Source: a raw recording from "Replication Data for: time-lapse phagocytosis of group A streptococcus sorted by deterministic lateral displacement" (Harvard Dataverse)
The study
The authors sort group A Streptococcus by cluster size in a microfluidic deterministic lateral displacement device, then film human neutrophils with the sorted fractions.

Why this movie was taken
The collection has two fields for each of two fractions, small and large clusters, to record phagocytosis; there is no bacteria-free control. This is one small-fraction field (singlets, doublets, clusters up to about 10 µm). Heat-killed bacteria settled on a coated coverslip, live neutrophils were added, and imaging began about 30 min later at 37 °C, 5% CO2; no later stimulus is recorded. Single overlay: grey, DIC; green, bacteria stained with Oregon Green 488 (a dye that can bleach, not a viability reporter); blue, Hoechst 33342 nuclear stain, where bright bacteria may show faintly. Widefield, one plane, 1000 x 1000 px crop, 0.243 µm per pixel (about 243 µm across). 61 frames, one every 2 min (one interval of 142 s, ending at 22.4 min), 0 to 120.4 min. Fluorescence is smoothed and background-subtracted, with fixed contrast; bright pixels may clip. No bleach or drift correction. Brightness is not comparable with the large-cluster movies. Overlap does not distinguish attached from internalised bacteria. The field was not chosen for what it shows and may be uneventful.

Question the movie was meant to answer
How do neutrophils and bacteria of the small fraction interact, if at all, over about two hours?

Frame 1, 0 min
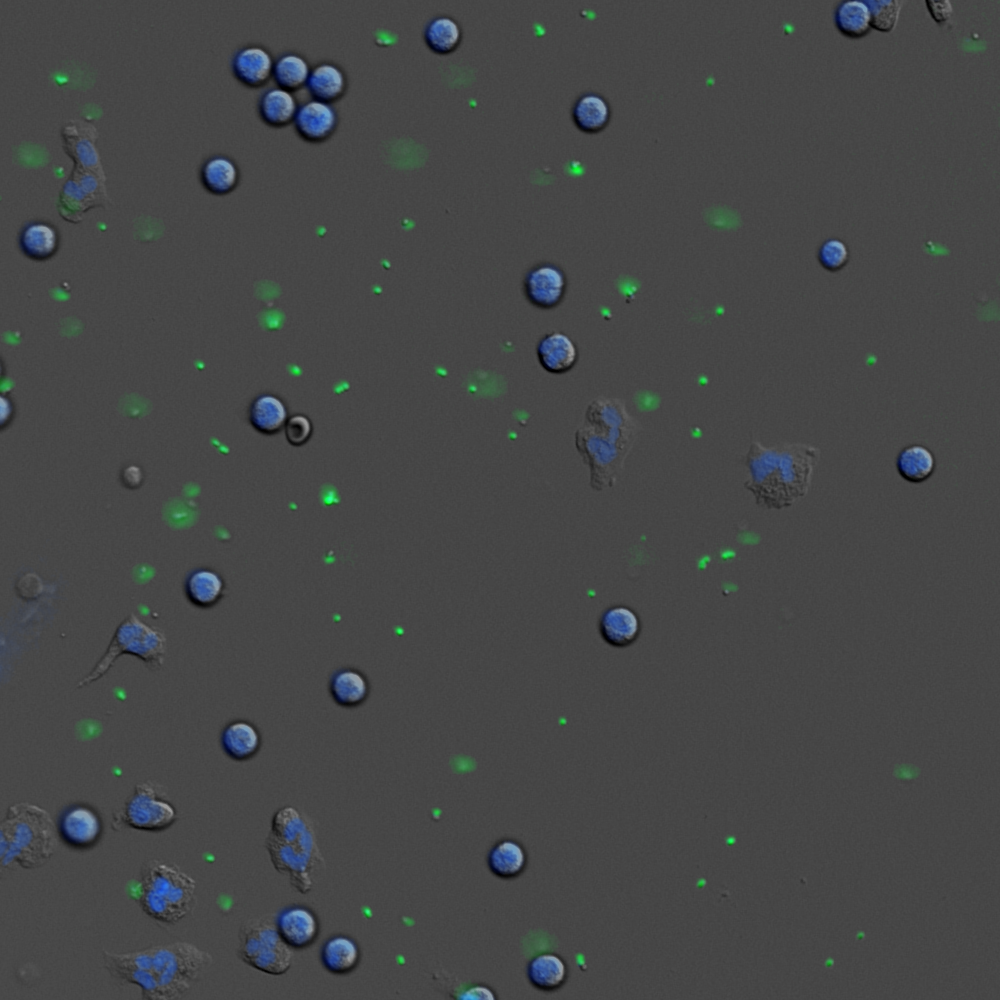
Human neutrophils have been placed among heat-killed group A Streptococcus, and the movie asks whether they find and engulf the small clusters. Neutrophils normally crawl by pushing out an actin-rich front and retracting the rear. They recognise bacteria through pattern-recognition receptors, and through Fc and complement receptors if opsonins are present (not stated here), then wrap membrane around them to form a phagosome. Dead streptococci cannot grow or respond, but their surfaces can still offer ligands, and a chain's size may affect how easily it is enclosed.

After about 30 min together, the cells are in mixed states. Roughly ten are flattened and ruffled, several elongated and one with a long tail; their lobed Hoechst-stained nuclei identify them as neutrophils, already adherent and probably motile. Most others remain round, with Hoechst across much of the cell body; they are probably unspread neutrophils, perhaps with some lymphocytes. A small anucleate, ring-like cell is probably a red cell, and a diffuse Hoechst smear at one edge suggests DNA from a damaged cell or a NET.

Most Oregon Green-stained bacteria are still free, as singlets, doublets and small clumps, some blurred because they lie off the focal plane. A few overlap or touch spread neutrophils, so uptake may have begun, but one plane cannot separate attachment from internalisation.

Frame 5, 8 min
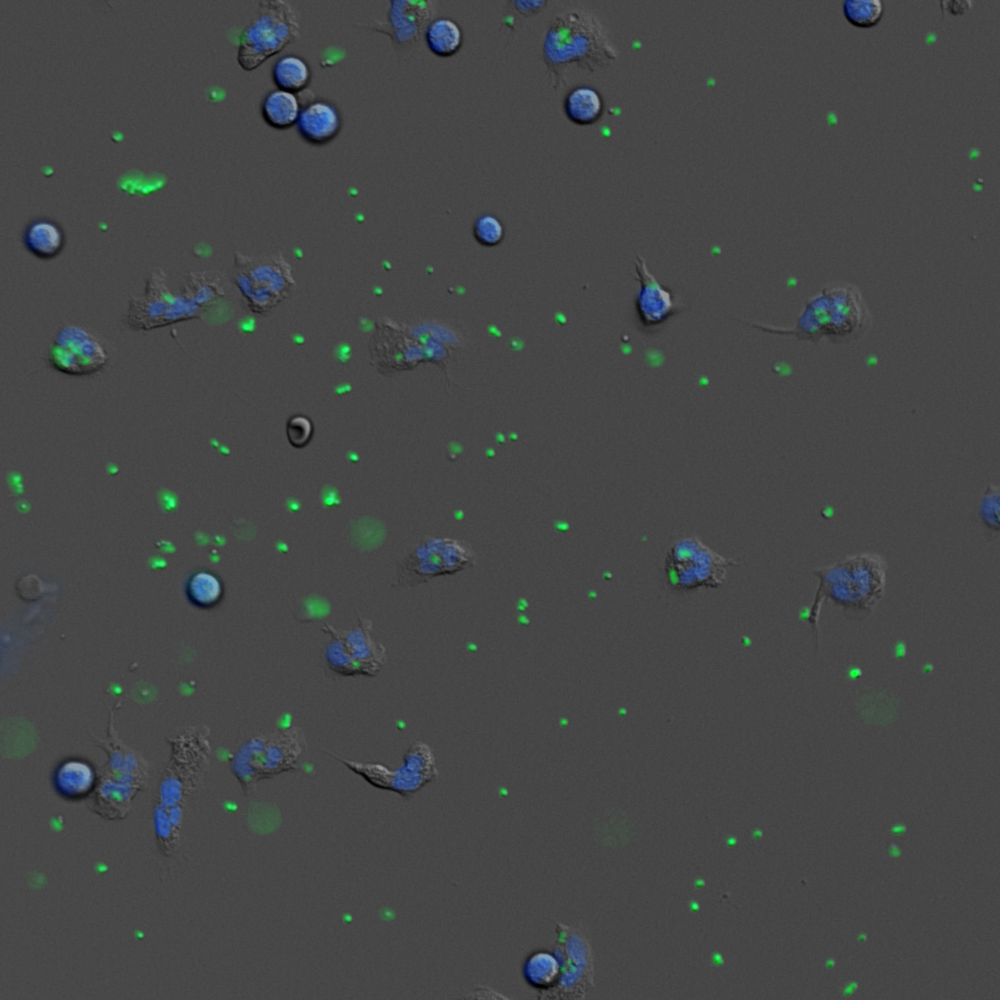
The round cells are activating: they adhere, flatten and begin to crawl, so in 8 min a mostly unspread population becomes mostly motile. The clearest case is the round cell beside the red cell, which bulges at its edge by 4 min, is elongated and leaving at 6 min, and is gone by 8 min. This supports the view that most round cells were resting neutrophils, though the roughly eleven still round could include lymphocytes. The trigger is unclear: the coated coverslip, warming or bacterial ligands could each contribute.

Bacteria are being picked up at the same time. Most spread neutrophils now carry Oregon Green signal beside their nuclear lobes. One probably keeps its cargo while crawling about 35 µm between 4 and 8 min, ending with a long retracting tail. Such co-movement means firm capture and suggests phagosomes, but attachment remains possible. Free bacteria remain plentiful, as out-of-focus ones are probably still settling and clusters arrive, including one about 12 µm long.

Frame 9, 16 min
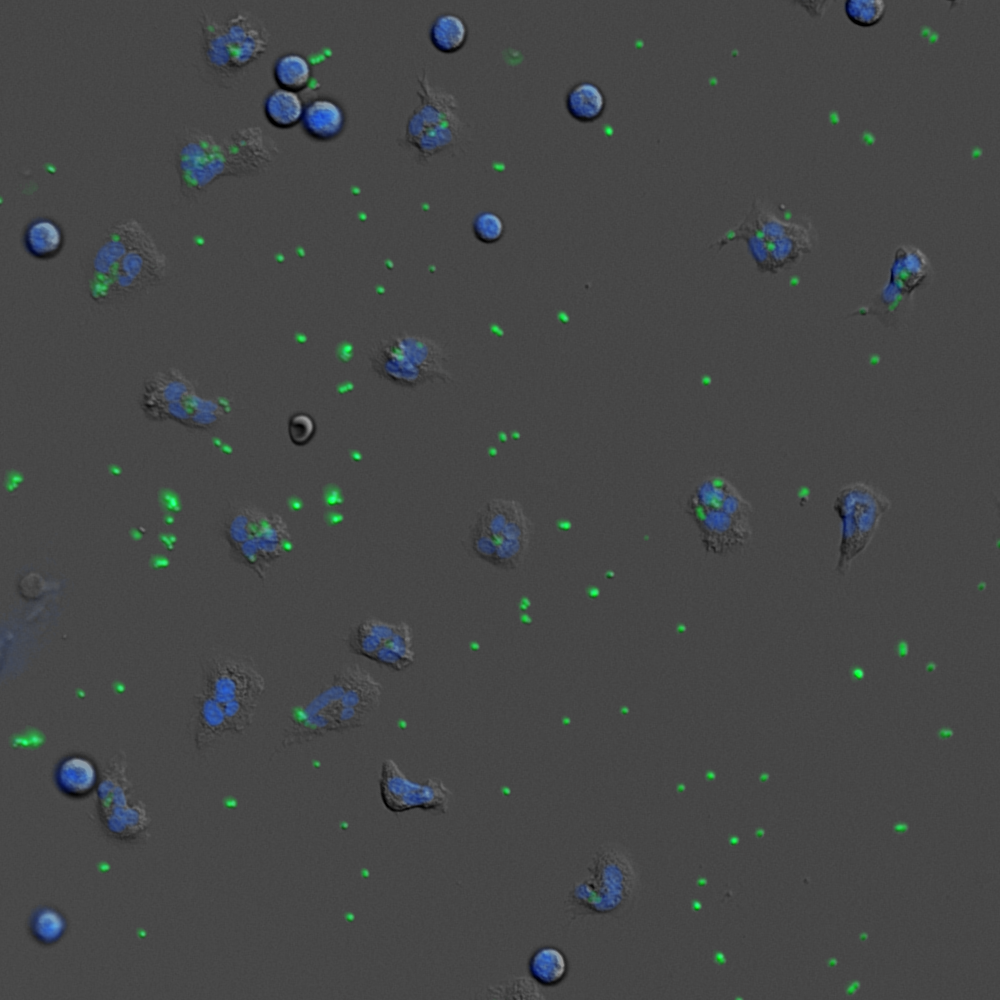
The neutrophils are now hunting effectively by contact, and one captures the roughly 12 µm cluster. A spread cell reaches it at 10 min, contracts around it by 12 min, then spreads and crawls off by 14-16 min with Oregon Green spread through its body, leaving none behind. The site is cleared within minutes, so this size does not prevent capture. Actin-driven wrapping into phagosomes probably follows, though firm surface binding is not excluded.

Activation and capture can follow each other quickly. One round cell near the free clumps pushes out a protrusion at 10 min, is polarised by 12 min, touches a settled clump at 14 min and carries signal at 16 min, when that clump is gone. About ten cells stay round, including one newly arrived, so activation is uneven.

Nearby untouched bacteria stay put, suggesting chance encounter limits uptake; chemotaxis cannot be judged. Fewer blurred bacteria remain, consistent with settling.

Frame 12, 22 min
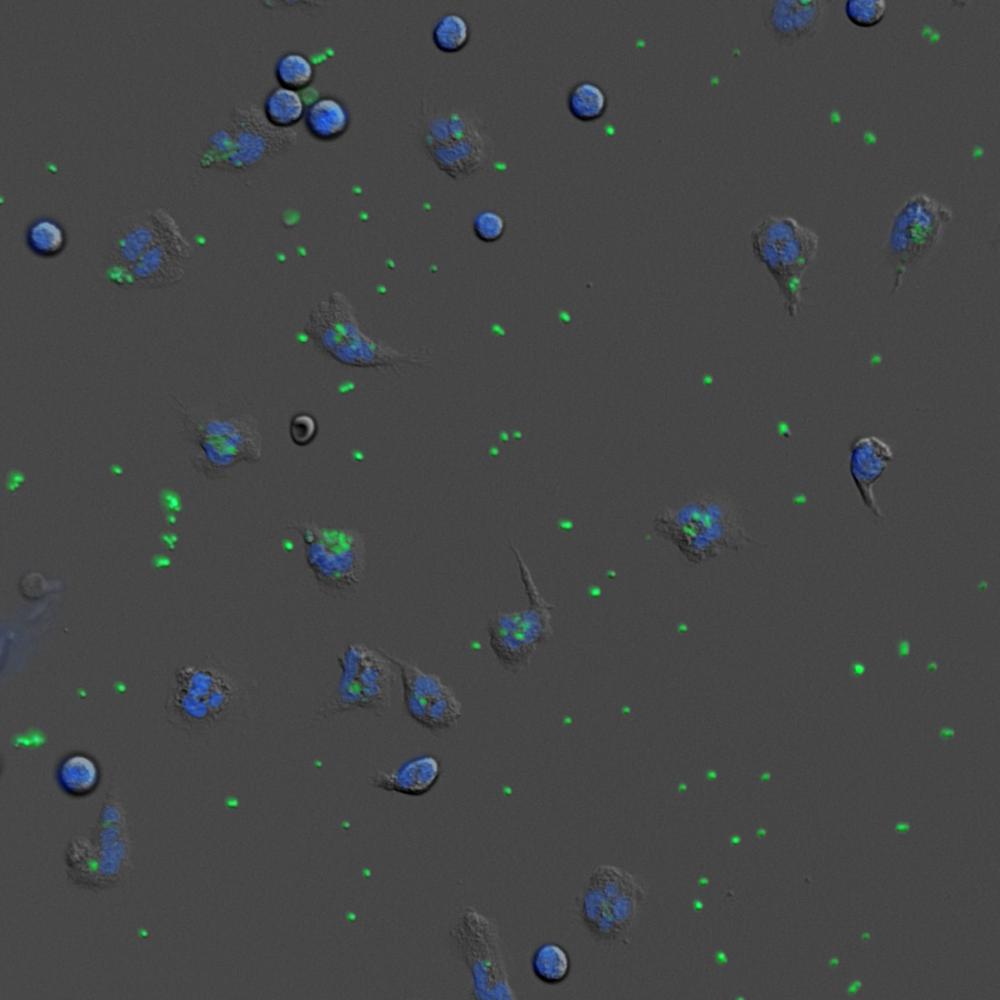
The crawling neutrophils are now accumulating cargo from successive encounters. The cell that took the settled clump earlier reaches two larger clumps by 18 min and crawls away with them; by 22 min its Oregon Green signal is gathered beside its nuclear lobes, consistent with phagosomes being carried inward, though surface attachment remains possible. It leaves behind a bacterium its edge had overlapped, so contact does not guarantee capture.

Another spread neutrophil contracts until nearly round at 18 min, pushes toward a bacterial pair by 20 min and has taken it by 22 min, trailing a long tail. Roundness can therefore be a brief phase of crawling, probably driven by actomyosin, as well as a resting state. Other crawlers clear a clump and a pair near the red cell.

About ten cells stay round, and bacteria beside them are untouched, so capture here depends on becoming motile. One isolated round cell disappears between 16 and 18 min, probably detaching. Uptake remains uneven: one spread neutrophil still shows no clear cargo.

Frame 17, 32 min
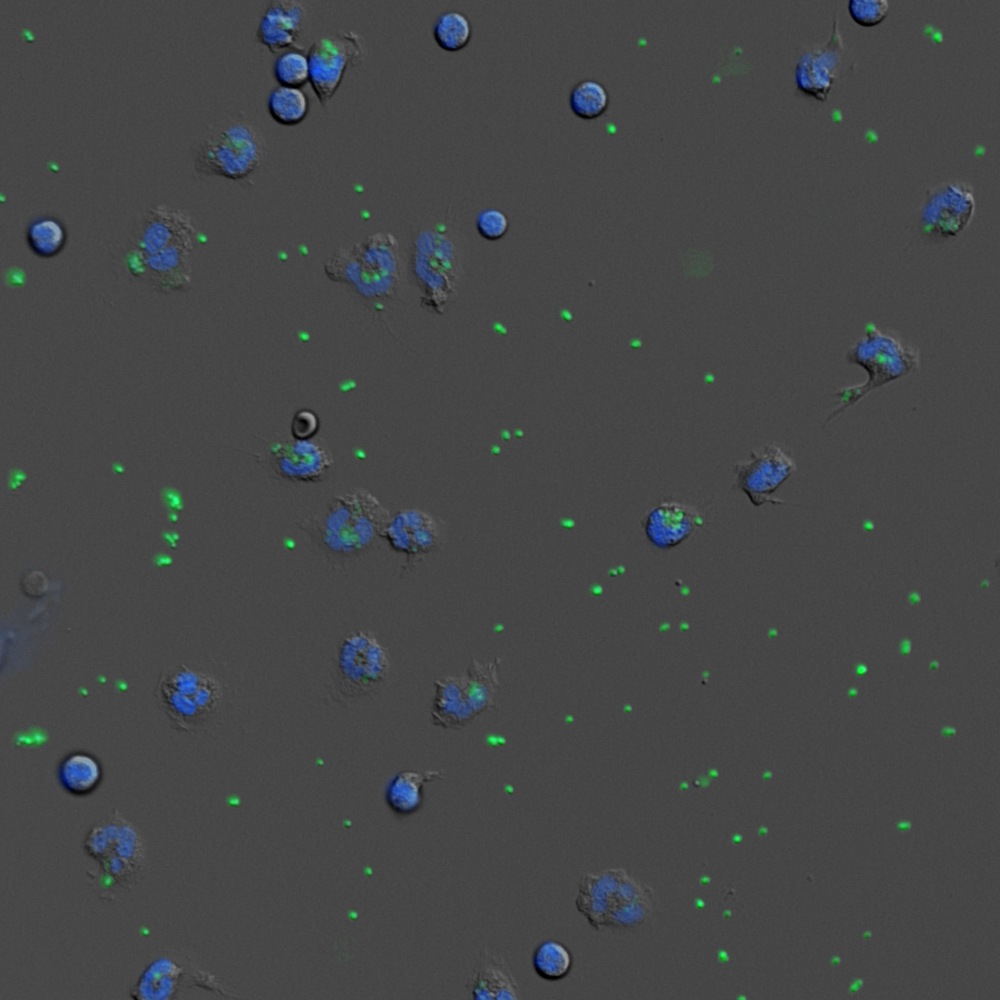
The neutrophils keep clearing bacteria wherever they crawl, while settling clusters partly replenish the supply. Two crawlers meet near the small round cell, and the scattered singlets and pairs between them are gone by 32 min. New bacteria appear elsewhere, so settling had not largely finished, as I suggested at 16 min.

Delayed activation also continues. One cell of the round trio stays round through 30 min, then by 32 min is polarised, with Oregon Green signal over it and the neighbouring clump gone. Some long-resting cells are therefore still responsive neutrophils; contact with bacteria may have triggered this one. About nine remain round.

Capture is not always secure: the long-tailed cell drags signal at its rear at 26 min and a bacterium lies behind it by 28 min, probably surface-bound cargo shed during retraction. Another crawler still carries bacteria in its tail at 32 min. A cell without obvious cargo alternately rounds and spreads almost in place, so contractility alone does not ensure capture.

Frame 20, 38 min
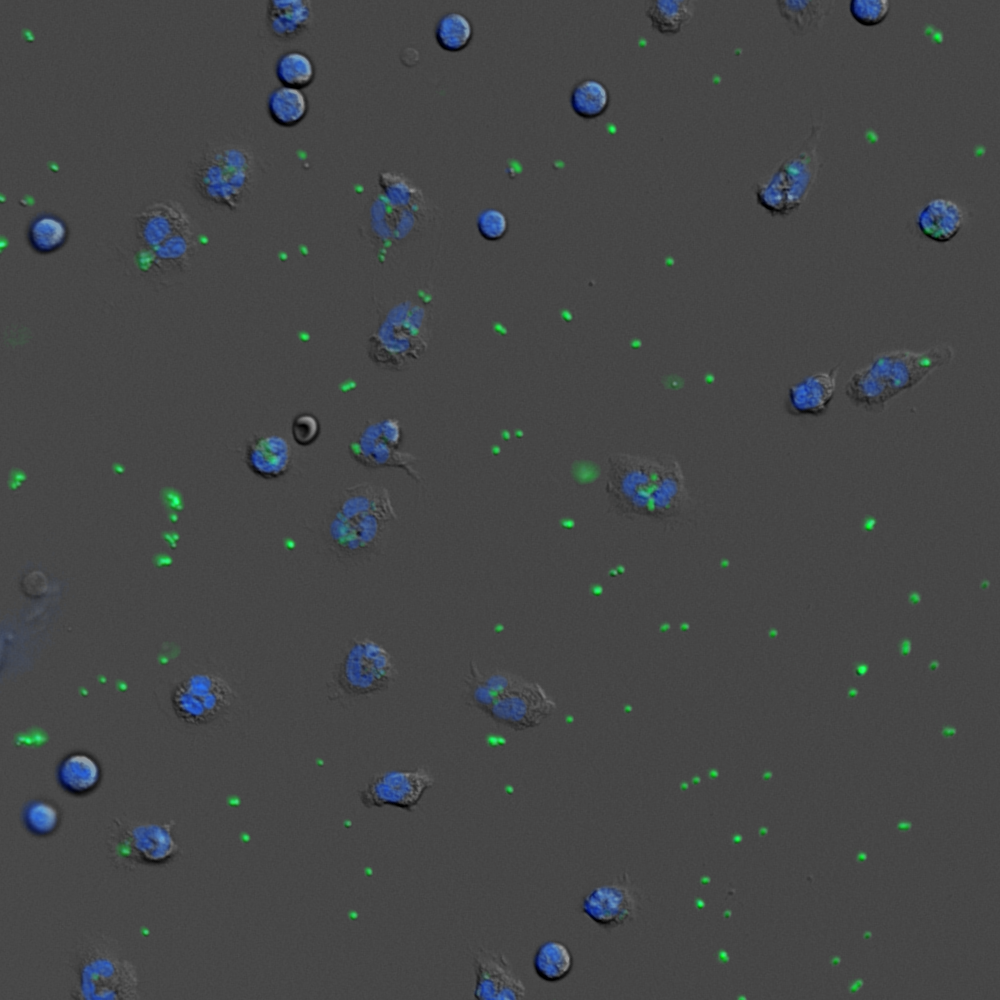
The neutrophils now show that captured bacteria can withstand shape change. The nearly round, loaded cell takes the bacterium at its edge, then flattens; its Oregon Green signal stays between the nuclear lobes through 38 min, favouring phagosomes over loosely bound cargo. The cell with bacteria in its tail retracts by 36 min without visibly leaving any behind, so retraction does not always shed cargo. Near the field's edge, another crawler covers a free bacterium by 34 min and moves away carrying signal.

Motility alone does not ensure uptake: one neutrophil crawls roughly 20 µm in 2 min, approaches the long-tailed cell and turns back without clear cargo. A round cell with a small protrusion at 32 min spreads by 38 min, also without obvious capture.

A smooth round cell apparently shifts over 30 µm per interval without protrusions, probably drifting unattached. A large clump and two smaller bacteria also vanish with no crawler over them, so not every loss is phagocytosis. New arrivals continue.

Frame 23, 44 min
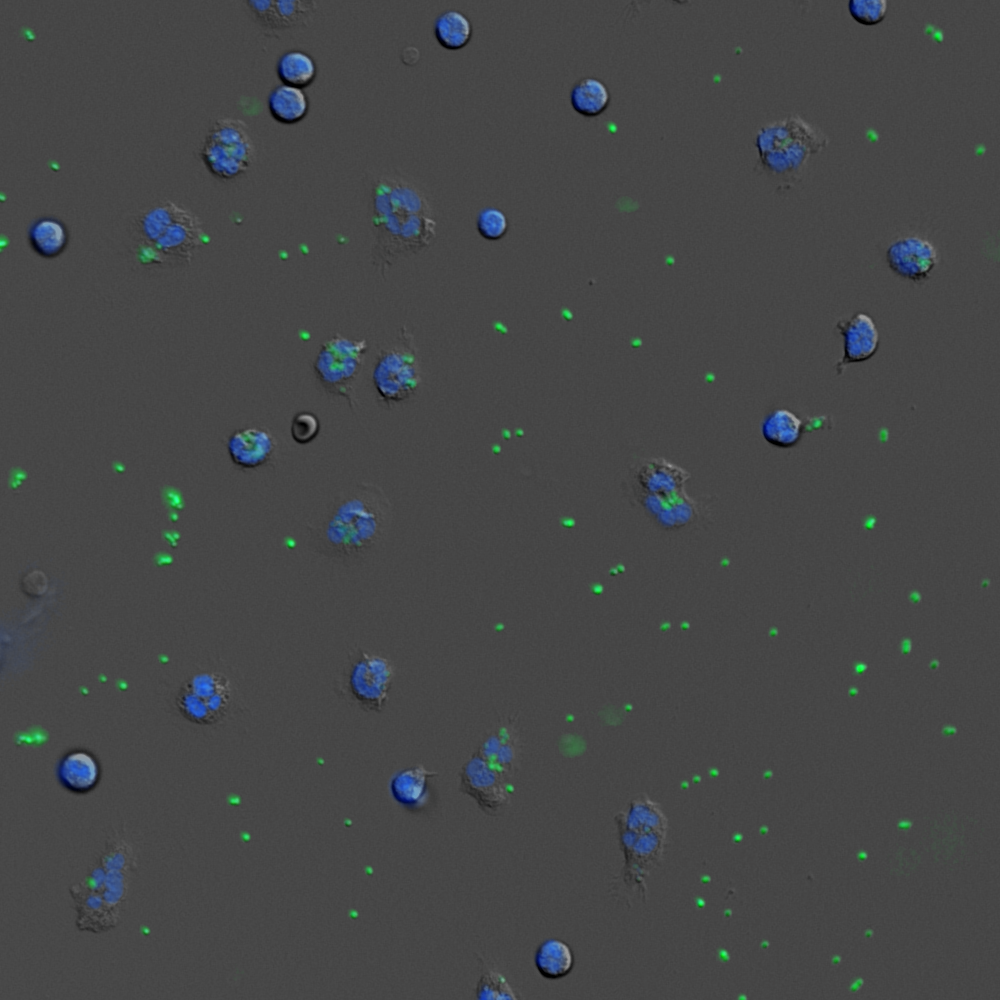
The neutrophils are still adding cargo as they crawl, while the long-tailed cell shows how awkward rear-held bacteria can be. It turns sharply between 38 and 40 min and drags bacteria in its tail through 42 min; by 44 min its body is round, with cargo in a shorter tail. Actomyosin probably retracts the rear while adhesions or bound bacteria resist. This retention tempers the earlier shedding, but the cargo may still be external.

Elsewhere, one crawler covers the pair above the red cell, and another takes the pair at its edge by 44 min, with signal between its nuclear lobes. The loaded, spread cell keeps its central cargo as its shape changes, again favouring phagosomes.

The long-tailed cell's neighbour elongates, migrates and rounds up without clear cargo. Nine cells stay round; another disappears by 40 min, probably drifting away. Two bacterial spots also vanish without a crawler, while new blurred clusters arrive, so clearance cannot be read from free bacterial number alone.

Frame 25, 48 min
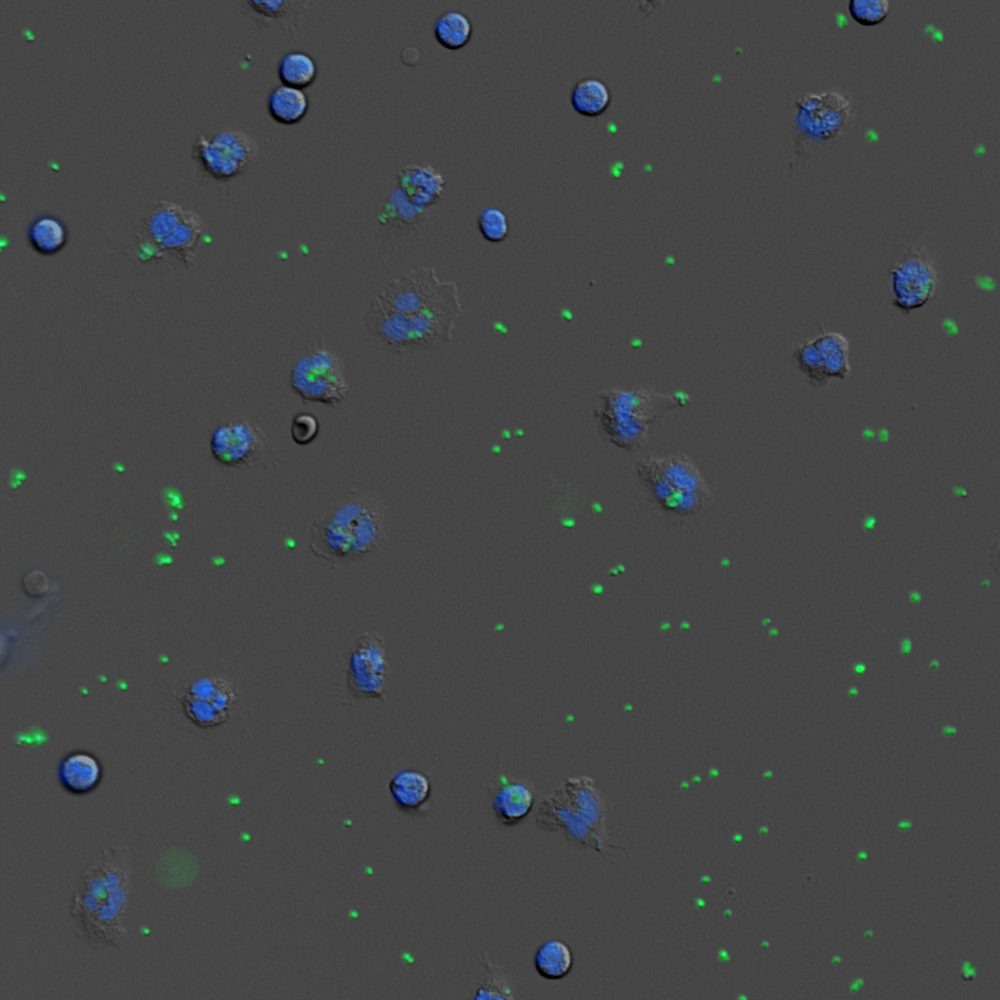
The long-tailed neutrophil shows that carrying bacteria at its rear does not stop it capturing more at its front. Nearly round at 44 min, it spreads and crawls about 40 µm by 48 min, probably by renewed actin-driven protrusion. Its front reaches a lone bacterium by 46 min, and at 48 min that site is empty and the cell has signal beside its nucleus, as expected if the bacterium was internalised and carried inward. The older cargo still trails at the tail tip, and so is probably surface-bound or caught in a rear that resists retraction.

Near the red cell, one of two neighbouring crawlers sweeps over a bacterium by 46 min and backs off with signal among its nuclear lobes; the other opens a broad lamella. A loaded crawler rounds up yet keeps its cargo. Another cell polarises at 46 min, then rounds again by 48 min without clear cargo.

Nine cells stay round, with adjacent bacteria untouched. Several clusters newly come into focus, so settling still offsets clearance.

